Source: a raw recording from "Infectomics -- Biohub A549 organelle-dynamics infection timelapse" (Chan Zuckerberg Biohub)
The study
Live A549 human lung adenocarcinoma cells carrying a fluorescent organelle reporter and a viral-infection sensor are filmed over time on a combined label-free and light-sheet microscope, with and without flavivirus. With this marker, nine fields were filmed uninfected (well A1) and nine with Zika virus at MOI 5 (well B1).

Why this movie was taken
It is one uninfected control field (no virus or vehicle added), for comparison with the Zika fields. Top panel: fluorescence, green = SEC61B (endoplasmic reticulum), magenta = mCherry infection sensor. From general knowledge, not the record, such sensors are anchored in the endoplasmic reticulum and move into the nucleus when cut by the viral protease. Bottom panel: label-free phase of the same field, one plane. 55 frames, 30 min apart, from 3 h to 30 h after the other wells were infected (taking the archive's time as the first frame); 0.186 µm per pixel. Fluorescence is a projection that may not span the cells' depth, shown with gamma 0.7 and fixed contrast; bright parts can saturate. Bleaching, drift and focus are uncorrected. Fields of one well may overlap. The field was not chosen for any event.

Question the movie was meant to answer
Without virus, how do the cells, the endoplasmic reticulum marker and the sensor's brightness and location behave over this period?

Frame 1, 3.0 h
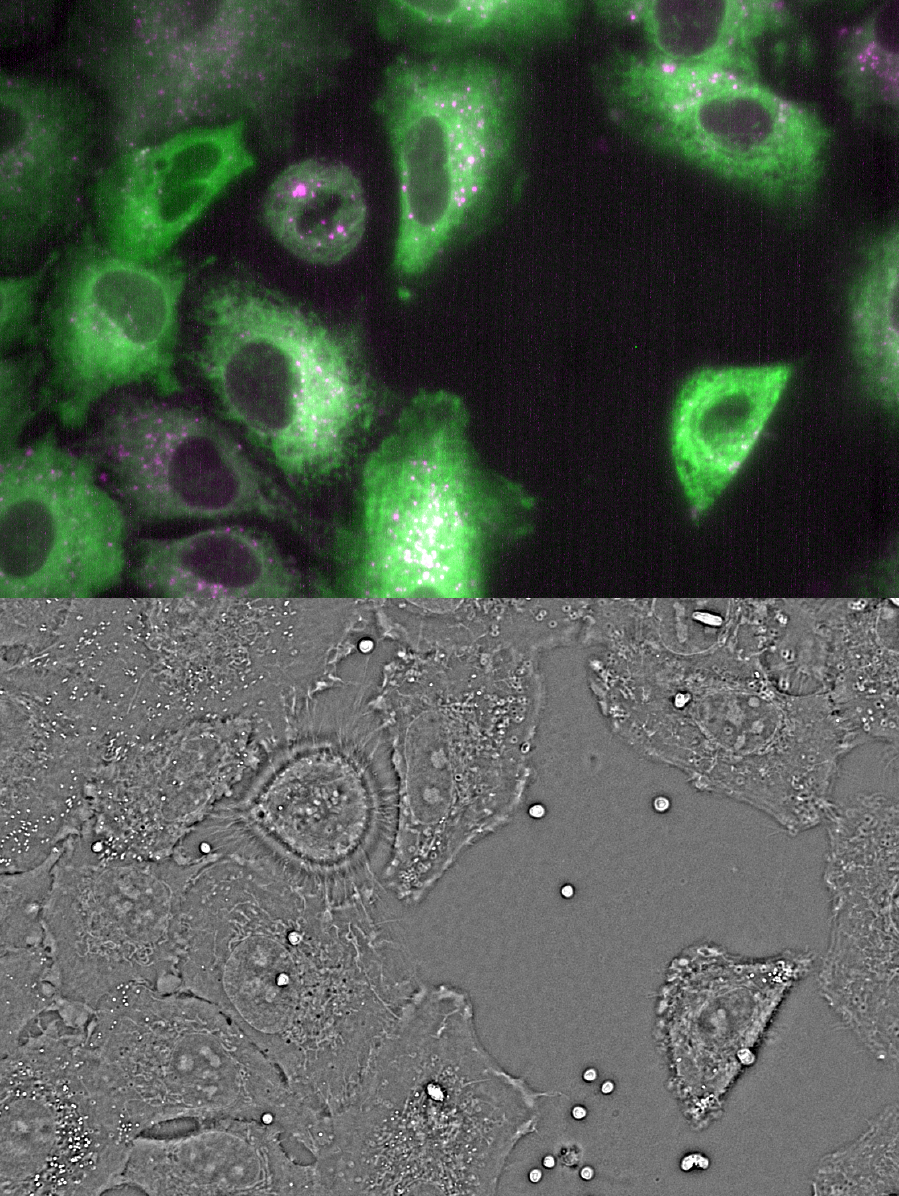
These A549 cells are flat, spread epithelial cells whose endoplasmic reticulum (ER) runs from the nuclear envelope out to the cell edge. SEC61B, a subunit of the protein-translocation channel, marks this membrane: it rims the nuclei, is densest beside them, and thins into a lacy periphery. Its level varies widely between neighbours, probably because each cell expresses a different amount of the reporter. The sensor is generally designed to stay tethered to the ER until a flaviviral protease cuts it and its mCherry enters the nucleus. With no virus here, this field tests how far location and brightness drift through growth, division and stress alone.

At the start, the sensor signal sits mainly in cytoplasmic puncta, not an even ER pattern. These may be lysosomes, where mCherry resists degradation, or aggregates. Most nuclei are dark for the sensor, but a few weakly SEC61B-positive cells have a faint nuclear tint, a baseline to remember when judging cleavage.

The cells form a loose sheet with an open gap holding one isolated, compact cell. One cell at the gap's edge is in mitosis: it has rounded up on radiating retraction fibres, and its ER surrounds an irregular, SEC61B-poor centre where the chromosomes probably lie. Interphase neighbours keep intact nuclei with clear nucleoli.

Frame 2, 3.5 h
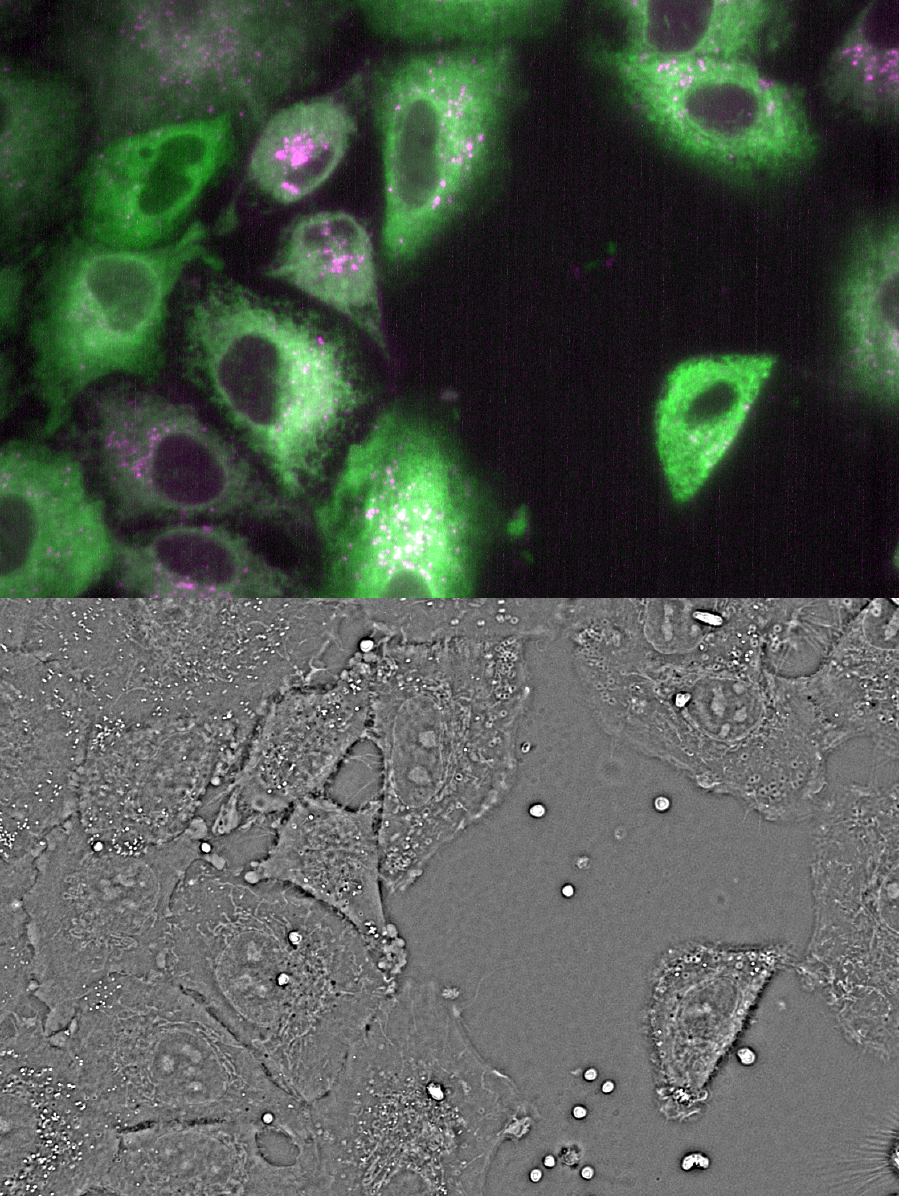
The mitotic cell has completed chromosome segregation and most or all of cytokinesis within this half hour, leaving two daughters that are already flattening. Each has a SEC61B-rimmed, SEC61B-poor nuclear area, as expected once ER membrane has wrapped the chromosomes to rebuild the envelope. The daughters are drawn out into tapered ends with small blebs. They are probably respreading along adhesions that the retraction fibres preserved, though gaps still separate them from neighbours.

Both daughters inherited sensor puncta, now gathered in bright clusters beside and partly over the nuclei. If these are lysosomes, microtubules may be drawing them toward each centrosome, while the cells' remaining thickness adds to their brightness. The signal stays punctate rather than filling the nuclei, so division has not mimicked sensor cleavage here.

At the far edge of the gap, radiating fibres now surround a cell mostly outside the field, probably another one rounding for mitosis. The isolated cell remains compact.

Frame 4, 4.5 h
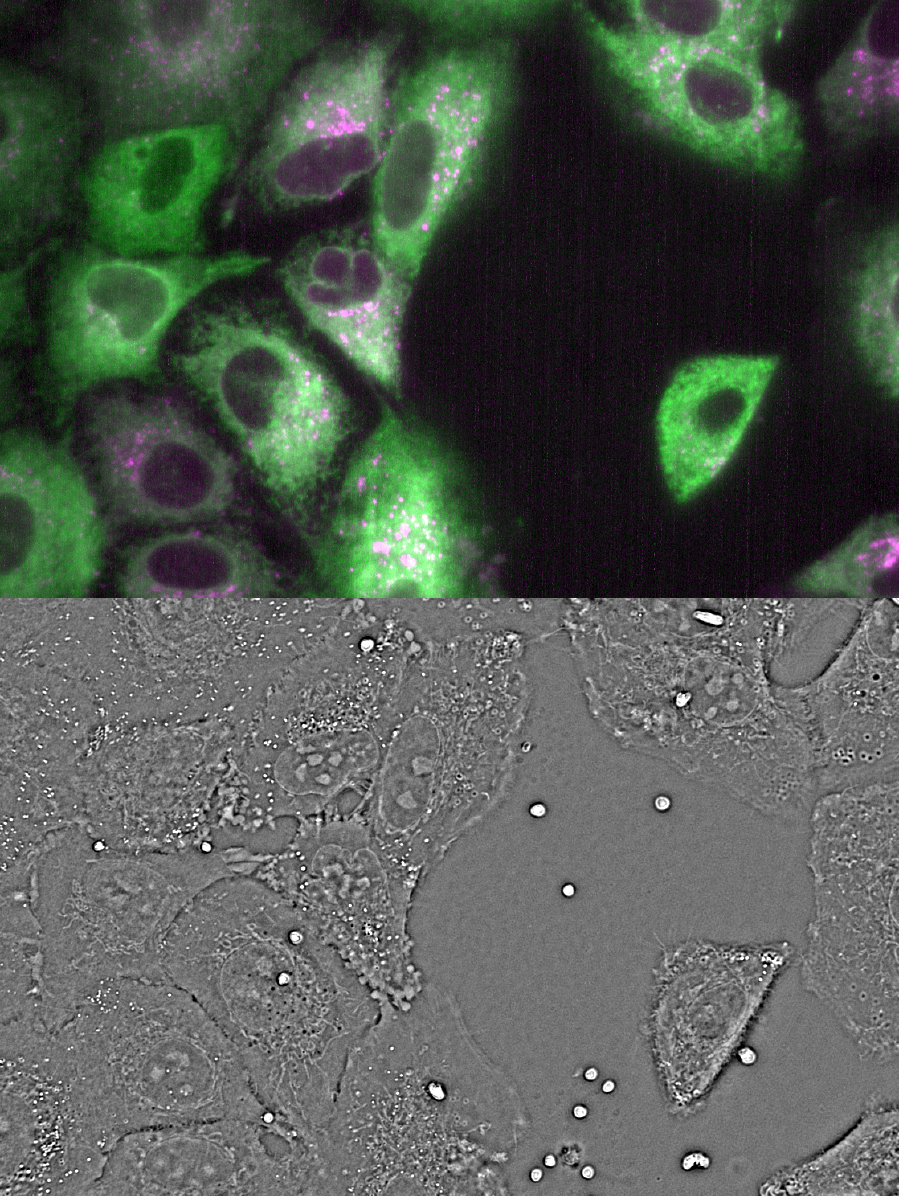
Both daughters are completing mitotic exit: they flatten against their neighbours, closing the space beside the upper one, while their nuclei expand and nucleoli become distinct, most clearly in the upper daughter. The lower daughter's nucleus has resolved into several lobes separated by SEC61B-positive membrane. The envelope probably formed around chromosome groups that had not packed into one mass; deep folds or separate micronuclei are both possible, and missegregation is not established.

The sensor puncta have moved off the nuclei to the sides facing away from the sister cell. This mirror-image arrangement fits gathering near the centrosomes, which sit poleward after division, and their spreading out as the cells thin. Both nuclei keep a faint, diffuse sensor tint, much like weakly SEC61B-positive neighbours, so this remains baseline rather than cleavage.

Across the gap, the mostly hidden cell appeared rounded at 4.0 h and is now spread with clustered puncta, supporting the suspected mitosis, though its division was not seen. The isolated cell stays compact.

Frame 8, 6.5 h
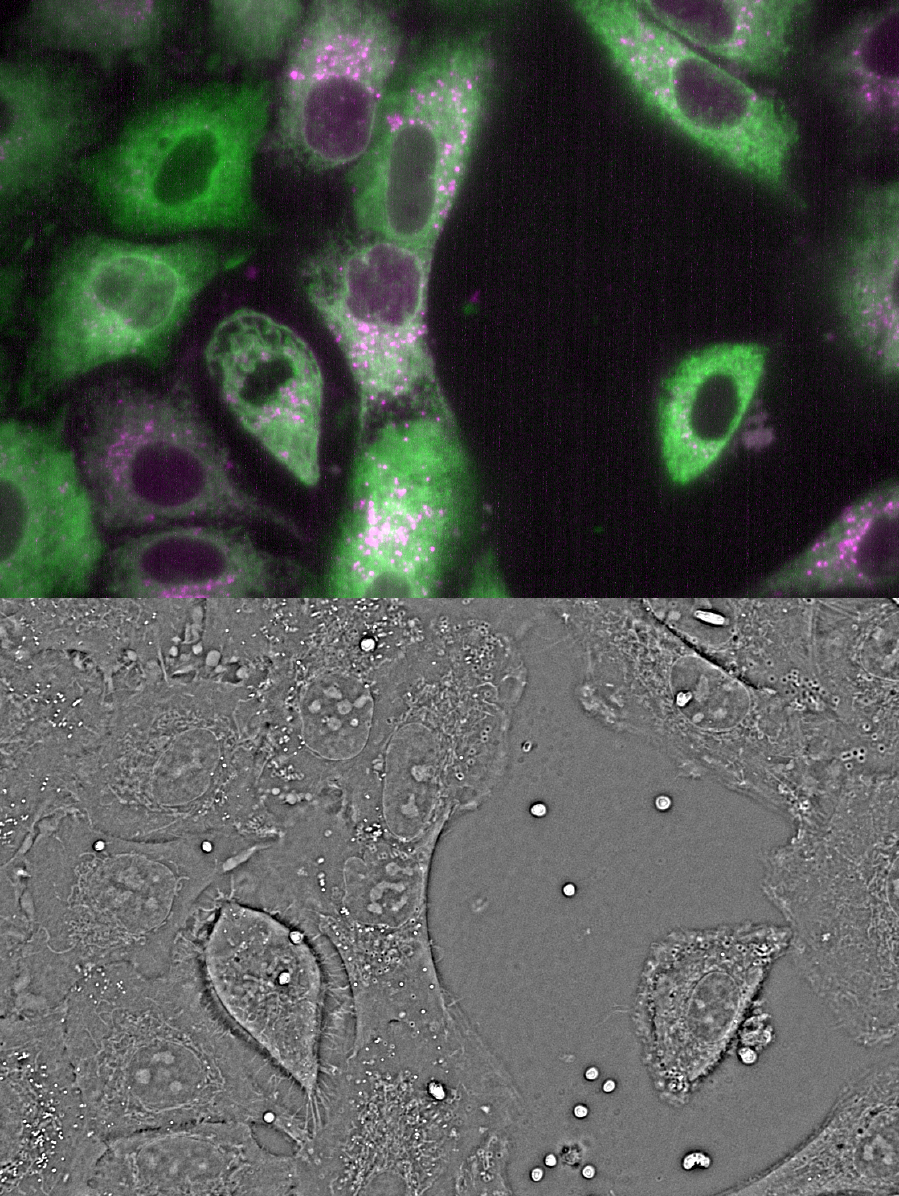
A second cell, beside the lower daughter, has entered mitosis abruptly: its nucleus was still rimmed by SEC61B at 6.0 h, but by 6.5 h the envelope rim is gone. Its ER has pulled back from the lacy periphery into coarse strands and a layer beneath the cell surface, leaving an irregular SEC61B-poor centre, probably condensed chromosomes in prometaphase or metaphase. The cell has contracted onto retraction fibres that keep its anchorage. Its sensor puncta lie mostly on one side of the chromosomes, with a few opposite, perhaps near the spindle poles, and the sensor does not fill the chromosome area.

Another cell, at the sheet's outer edge beyond the brightest cell, probably passes through mitosis too. It was flat at 5.5 h, rounded on long retraction fibres at 6.0 h, and by 6.5 h blebbing margins have refilled the bared substrate. Most of it lies outside the field, so division itself is not shown.

The lower daughter's nuclear lobes joined into one notched outline by 5.0 h and have since smoothed, favouring a folded or incompletely merged nucleus over lasting micronuclei. Both daughters keep a diffuse nuclear sensor tint without virus.

The isolated cell keeps its intact nucleus, but sensor-positive vesicles cling to its side from 5.5 h; whether it shed or captured them is unclear.

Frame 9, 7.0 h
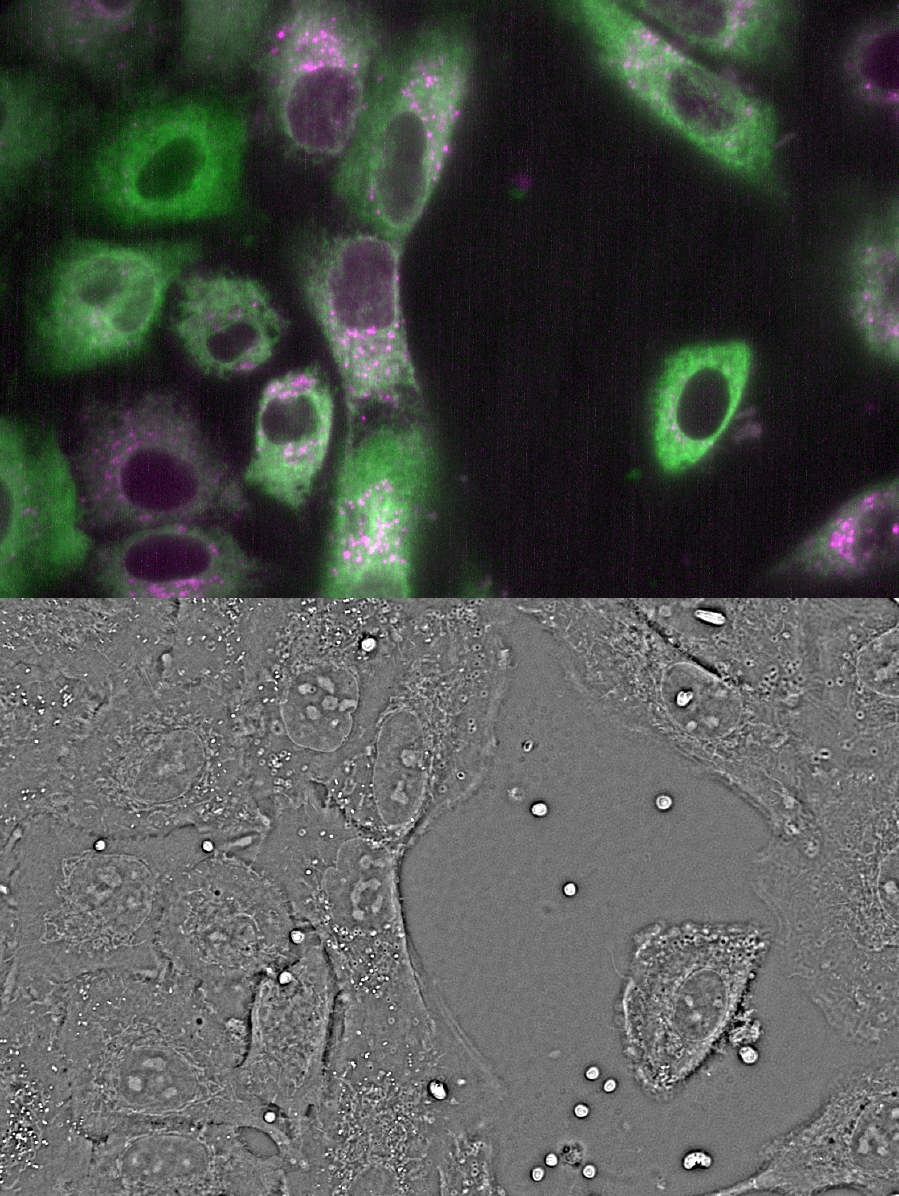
The second mitotic cell has divided and is already leaving mitosis: in its place lie two separate cells, each with ER enclosing a SEC61B-poor nuclear area, so segregation, most envelope rebuilding and at least most of cytokinesis fit within 30 min. The daughters differ in pace. The upper-left one has spread almost flat, its ER reaching a lacy edge around a small, bent nucleus; the lower-right one stays narrow and thick, with a rounder nucleus and denser ER.

The sensor puncta were divided unequally, most going to the lower daughter, as expected if organelles already lying mainly on that side of the chromosomes were simply partitioned by position. Here they flank the nucleus, including the side facing the sister, so the poleward, centrosome-linked gathering suggested for the first division is not a general rule. Neither new nucleus fills with sensor, so a second open mitosis also leaves no cleavage-like signal.

The isolated cell remains compact and undivided.

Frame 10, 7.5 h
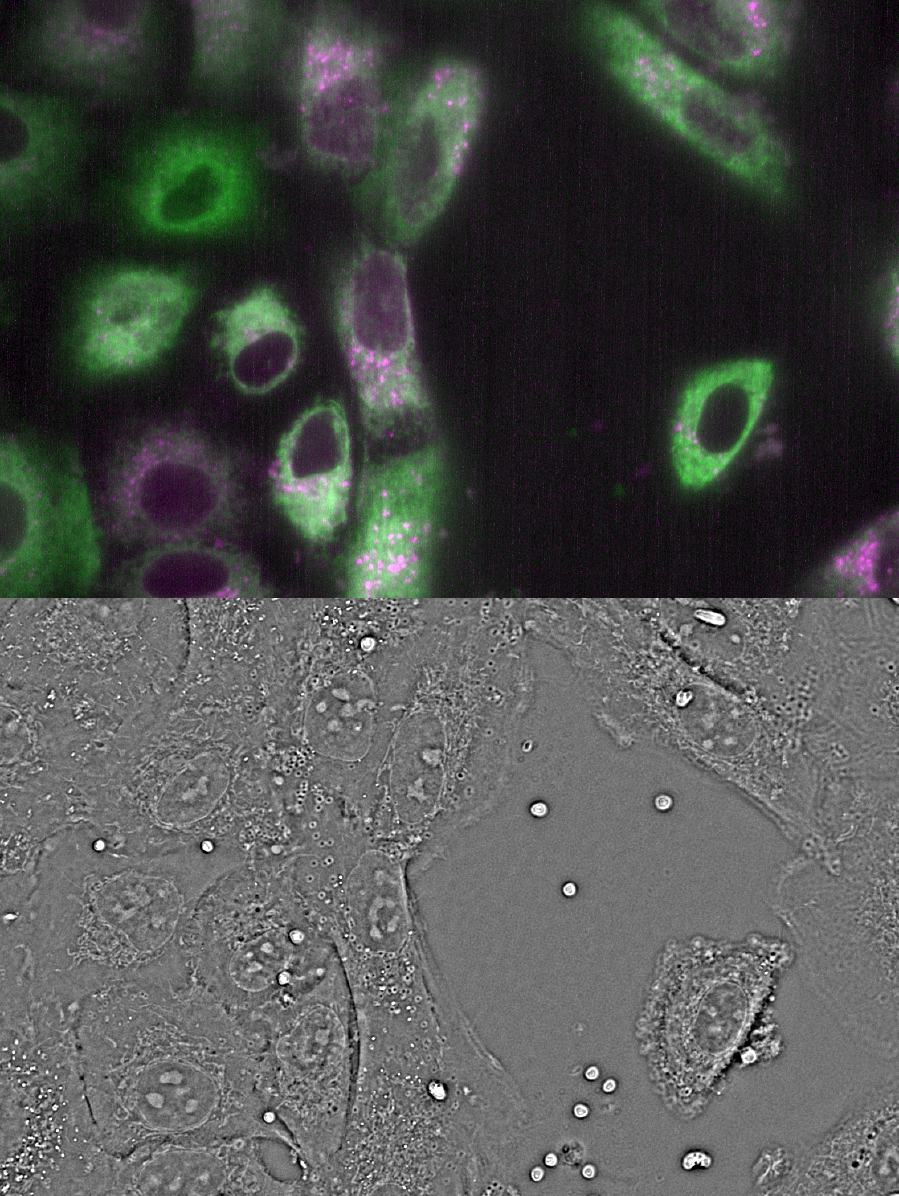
Both second-division daughters are now in early G1 and rebuilding interphase nuclei. The upper-left nucleus has swelled from a small, bent shape into a smooth oval, and the lower-right one has enlarged and lengthened; both have continuous SEC61B rims, and nucleoli stand out in phase. Nuclear import and chromatin decondensation probably drive the swelling, with ER supplying envelope membrane. The lower-right daughter has also flattened against its neighbours.

Each nucleus now lies toward the sister cell, with the ER mass on the far side. In the lower-right daughter, the sensor puncta have left the sister-facing side and collect beyond the nucleus. This mirror symmetry matches the first division, so my 7.0 h doubt was premature: the polarity may simply take longer to appear. A shifted imaging depth could exaggerate the ER's apparent compaction.

Both nuclei keep only the faint sensor tint of undivided neighbours, with no cleavage-like filling. The isolated cell stays compact, and its apparent displacement is shared by its neighbours, so it is drift rather than migration.

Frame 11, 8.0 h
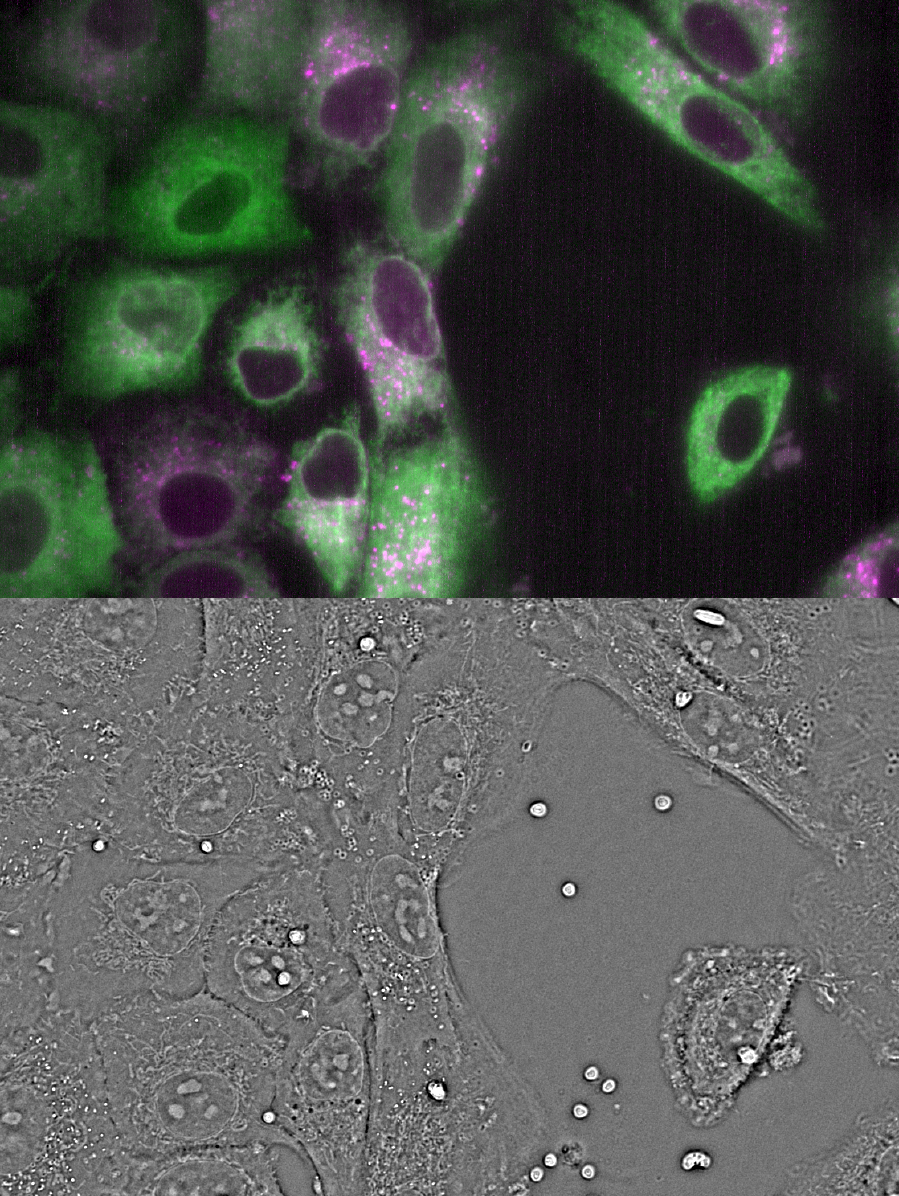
The second-division daughters continue through early G1, now reshaping their nuclei more than enlarging them. In both, SEC61B outlines a nuclear face that is flattened or slightly indented toward the dense ER mass, away from the sister. Sensor puncta line that face in the lower-right daughter. The persistent mirror symmetry fits a centrosome-centred microtubule array gathering organelles there and perhaps pressing on the still-soft envelope, though no centrosome is marked and overlapping ER could mimic a dent.

Lacy ER strands now reach farther around both daughters, and the steep phase edge beside the lower-right one has softened, consistent with further flattening. But ER looks broader and nuclear rims sharper in undivided neighbours too, so imaging depth has changed and at least part of the 7.5 h compaction was optical.

Nuclear sensor tint is clearer in divided and undivided cells alike, clearest in the first-division daughters, while the puncta remain cytoplasmic: still baseline, not cleavage-like accumulation. The isolated cell remains compact and undivided.

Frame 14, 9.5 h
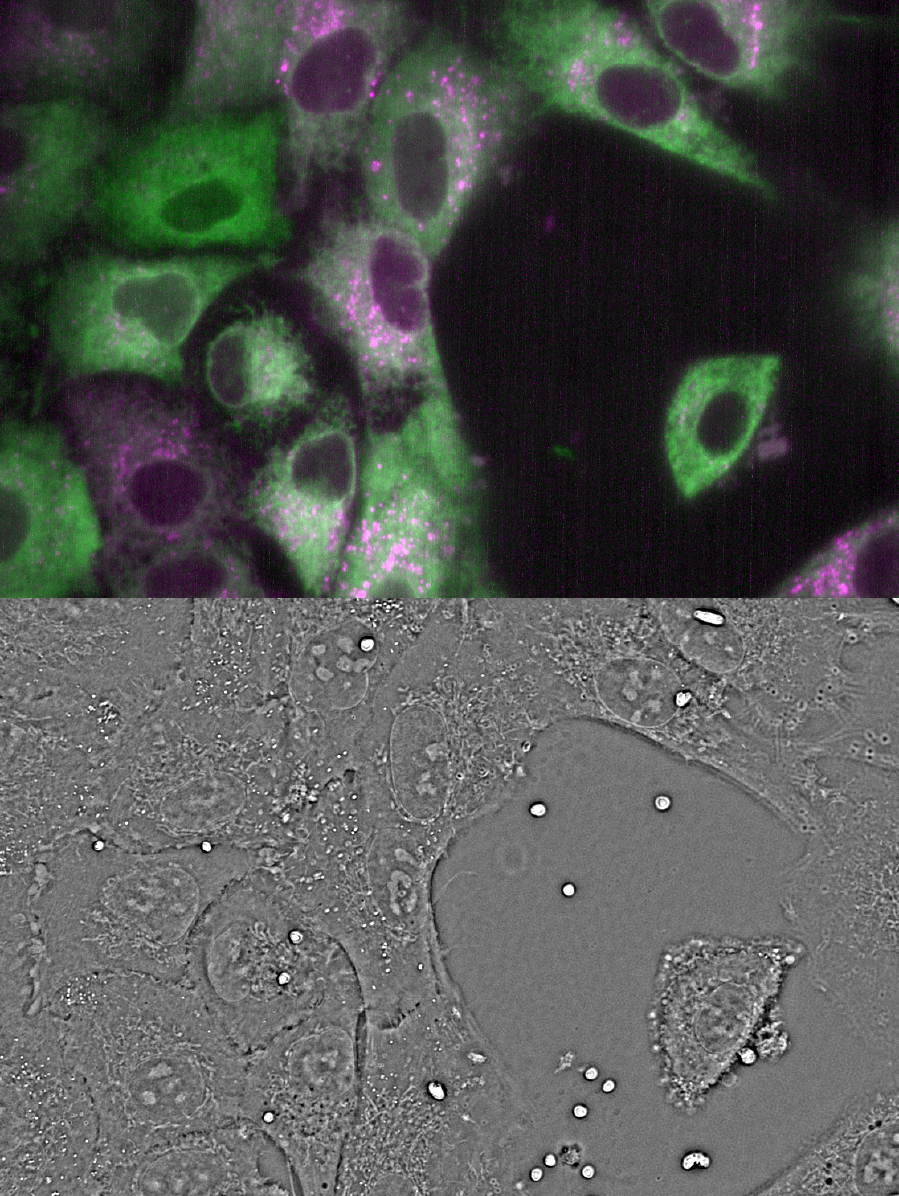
The upper-left second-division daughter reorients its interior: its nucleus moves from the sister-facing side to one flank by 9.0 h and stays there, while the dense ER mass shifts to the opposite flank. The SEC61B-defined axis turns as a unit by roughly a quarter turn, probably through microtubule and dynein forces repositioning the centrosome and nucleus as the cell spreads. Its sister keeps the old orientation, so the mirror symmetry I called persistent was a temporary legacy of division. The turning daughter's broad, ER-poor margin suggests its cortex has spread ahead of its ER.

The lower first-division daughter's nucleus becomes notched again by 8.5 h and deeply cleft from the gap-facing side by 9.0 h, so its earlier smoothing was not a lasting repair. A reopened fold from its lobed reassembly or new cytoskeletal pressure could explain this; neither is distinguished here.

Sensor puncta remain cytoplasmic and nuclear tint stays at baseline, even in the cleft nucleus. The isolated cell remains compact and undivided.

